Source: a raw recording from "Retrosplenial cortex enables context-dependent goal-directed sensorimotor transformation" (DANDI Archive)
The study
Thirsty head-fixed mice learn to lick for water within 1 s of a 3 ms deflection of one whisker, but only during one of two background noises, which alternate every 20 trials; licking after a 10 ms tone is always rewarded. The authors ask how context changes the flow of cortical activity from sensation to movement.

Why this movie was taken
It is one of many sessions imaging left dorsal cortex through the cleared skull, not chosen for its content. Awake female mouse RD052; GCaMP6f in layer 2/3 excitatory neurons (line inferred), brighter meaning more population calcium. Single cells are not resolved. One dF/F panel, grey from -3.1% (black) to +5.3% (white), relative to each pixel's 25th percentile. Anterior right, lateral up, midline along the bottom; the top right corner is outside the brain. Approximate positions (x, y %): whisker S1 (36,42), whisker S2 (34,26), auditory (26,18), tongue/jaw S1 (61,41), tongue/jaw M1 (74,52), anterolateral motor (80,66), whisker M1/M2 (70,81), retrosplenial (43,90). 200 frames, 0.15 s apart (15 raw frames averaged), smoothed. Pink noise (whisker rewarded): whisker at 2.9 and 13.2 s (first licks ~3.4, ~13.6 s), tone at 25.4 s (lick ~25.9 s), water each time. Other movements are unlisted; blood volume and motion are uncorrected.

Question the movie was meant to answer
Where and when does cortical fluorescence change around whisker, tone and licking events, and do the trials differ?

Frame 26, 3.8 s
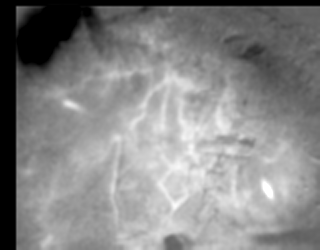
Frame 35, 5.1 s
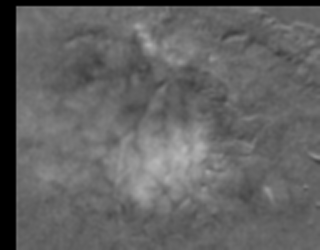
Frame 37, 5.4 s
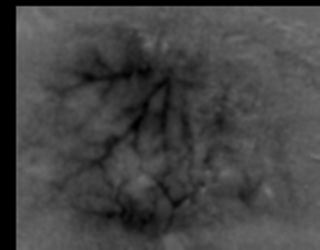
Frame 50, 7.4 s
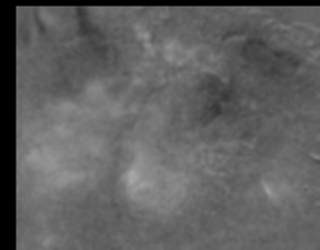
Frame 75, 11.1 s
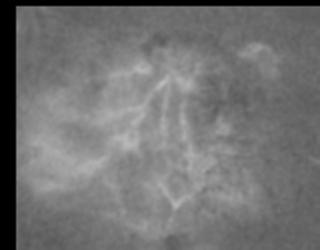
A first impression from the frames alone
A marginal feature is dark during movement and bright for seconds afterwards, like a signed gauge of brain position. Seen: at about the same anterolateral margin a dark mark is present in movement frames (3.3, 13.5, 22.1, 25.8 s). A bright crescent replaces it when the cortex darkens (5.8, 16.4, 23.6-23.9, 28.9 s). The crescent persists to 11.8 s after the first hit, is nearly gone at 12.8 s, is still clear at 20.4 s and faint at 21.3 s, so it outlasts the arterial darkening. Established: the brain shifts within the skull during body movement. Inference: the brain or its overlying fluid may rebound past its resting position and creep back over several seconds, possibly because dilated vessels change its volume. The notes treat the crescent only as a small shift. It may be a slow mechanical variable contaminating baselines between trials.

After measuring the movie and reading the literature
Bright rim is mostly rest; movement darkens it
A patch at the front-side edge of the imaged brain darkened in all 13 licking or movement bouts measured in five calcium-imaging recordings and looks bright in between mainly because of how zero is set; the image itself often swings the other way when a bout ends, but in these recordings the patch was not brightest then, so it is not a simple position gauge.

The test that would settle this, registering raw frames with focus and body video, cannot be run: only dF/F clips exist here. What follows rests on brightness and on fine image texture as a stand-in for displacement.

The reader saw a patch at the anterolateral margin that is dark in movement and bright for seconds afterwards, and read it as a gauge of the brain rebounding. The dark phase is real: 4 of 4 bouts in this movie and 13 of 13 GCaMP bouts in five movies from four mice. The bright phase is mostly rest. The patch is already 1.2-1.45% above zero from the first frame, because zero is each pixel's 25th percentile and movement fills about a third of the clip. Plateaus 0.1-0.9% above first rest remain unexplained; one decays, one rises, one is flat.

An opposite swing does exist. Texture beyond the cortex moves one way in a bout and reverses as it ends, in 12 of 14 bouts over six movies, 8 of them beyond a usable null; RD051 and RD047 do not show it convincingly. At the reversal the patch is below its pre-bout level in 12 of 14 bouts, so in those it is not a simple signed gauge. Counter-evidence: the one GFP bout is bright at its reversal, and a second later the patch exceeds its pre-bout level in 5 of 8 bouts of RD052's two movies. A delayed, smaller overshoot of the patch is therefore not excluded.

Two components of texture more than 40 px away predict the patch on held-out data in 5 of 6 movies (R2 0.84 here; RD047 fails), while one component gives only 0.29 here. Artery brightness predicts no better than its null. Within bright frames the level is unrelated to the texture component (r 0.05-0.10). That is seen; the cause is untested. A vein and outside texture keep similar ratios across phases in this movie (0.126, 0.112, 0.108), which suggests head or implant motion rather than brain slip, by inference.

I found no report in the source passages read. Licking-linked brain movement is known; the nearest opened paper, PMC12119086, describes it without a signed bout-end overshoot in the passages read. A residual offset before a stimulus was seen once, and no effect on cortical averages was tested. This is an ordinary artefact with a modest technical remainder.

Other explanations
1. Brain or fluid rebounds inside the skull and the patch gauges it (about 8%). For: texture reverses after 12 of 14 bouts, 8 of them past a usable null; GFP patch brightens with the reversal; delayed brightening in 5 of 8 RD052 bouts. Against: texture outside cortex carries the swing, vein and texture move in near-constant ratio, and the patch is below pre-bout level at the reversal in 12 of 14 bouts. Brain slip itself was not measured.
2. Arterial dilation changes brain volume (about 4%). For: bright plateaus near 16.5 and 24 s overlap arterial darkening. Against: artery alone gives held-out R2 0.13, equal to its null; reversal at 4.95 s precedes the arterial minimum at 5.7 s, and texture spikes at 7.2 and 8.7 s have none. Artery width was not measured, only brightness.
3. A marginal vein or muscle changing blood content (about 15% as a contributor, mainly to the plateaus). For: filling would darken and emptying brighten; GFP does not exclude it. Against: far texture predicts most variance; no vessel shape seen.
4. Calcium (under 2%). Against: marginal location, opposite sign to cortex during licking, a moving feature in the GFP mouse.
5. Stray light or a reflection on the implant modulated by tilt. Not separable from the best explanation. The upper-left corner covaries with the patch.

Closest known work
Nearest: PMC12119086 (opened). It states that body movements, especially locomotion onset, chewing and licking, move the brain relative to the skull; GFP changes at locomotion onset were attributed mainly to vessels. Same: licking-linked, non-calcium signals. Different: absolute shift at onset; no signed overshoot at bout end in the passages read.
PMC3919818 (opened): a skull-fitted plate is more stable than a simple head bar; with it, remaining motion is brain within skull. Relevance to this implant is my inference.
PMC7318612 (opened): licking and locomotion displace the brain, and axial shift changes intensity with either sign. Same principle, micrometre-scale two-photon.
PMC13313688 (source, opened): no report found.
Left as new: only the bout-end reversal of image texture in widefield clips, a technical detail. Other hits were seen as titles and openings only.

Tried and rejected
PROCESSING. The 25th-percentile subtraction could by itself produce the bright sign at rest, and probably does for most of it. Division by F0 turns small shifts at edges into bright/dark pairs. Averaging 15 raw frames (0.15 s) blurs individual licks, and could mix fast opposite movements, but cannot by itself make second-long plateaus. A 30 s excerpt with 3-4 bouts leaves few quiet windows and cannot separate drift from plateaus. Clipping affects 17% of GFP, 9% of RD051 and 8% of RD052b patch frames, none in the main movie.
REJECTED OR WITHDRAWN. A first texture window (R2 0.92) lay next to the patch, so it was replaced by a 40 px exclusion. The patch-PC2 link in quiet frames (r -0.58) vanished in a small leak-free region on bright frames (r -0.14). The comb texture predicts less (0.32-0.58 here; RD052b 0.29-0.35; GFP 0.43-0.56 with 2-3 PCs; near or little above null in RD051, RD039; fails in RD047), so prediction depends partly on same-side texture. My earlier statement that the plateaus are not decays was too broad: the 8.5-12 s one does decay. Rebound time constants (mostly 0.2-0.6 s, one 0.9 s) depend on the window. The 8.7 s spike has the patch slightly above rest (+0.28%), unlike the bout-end reversals.

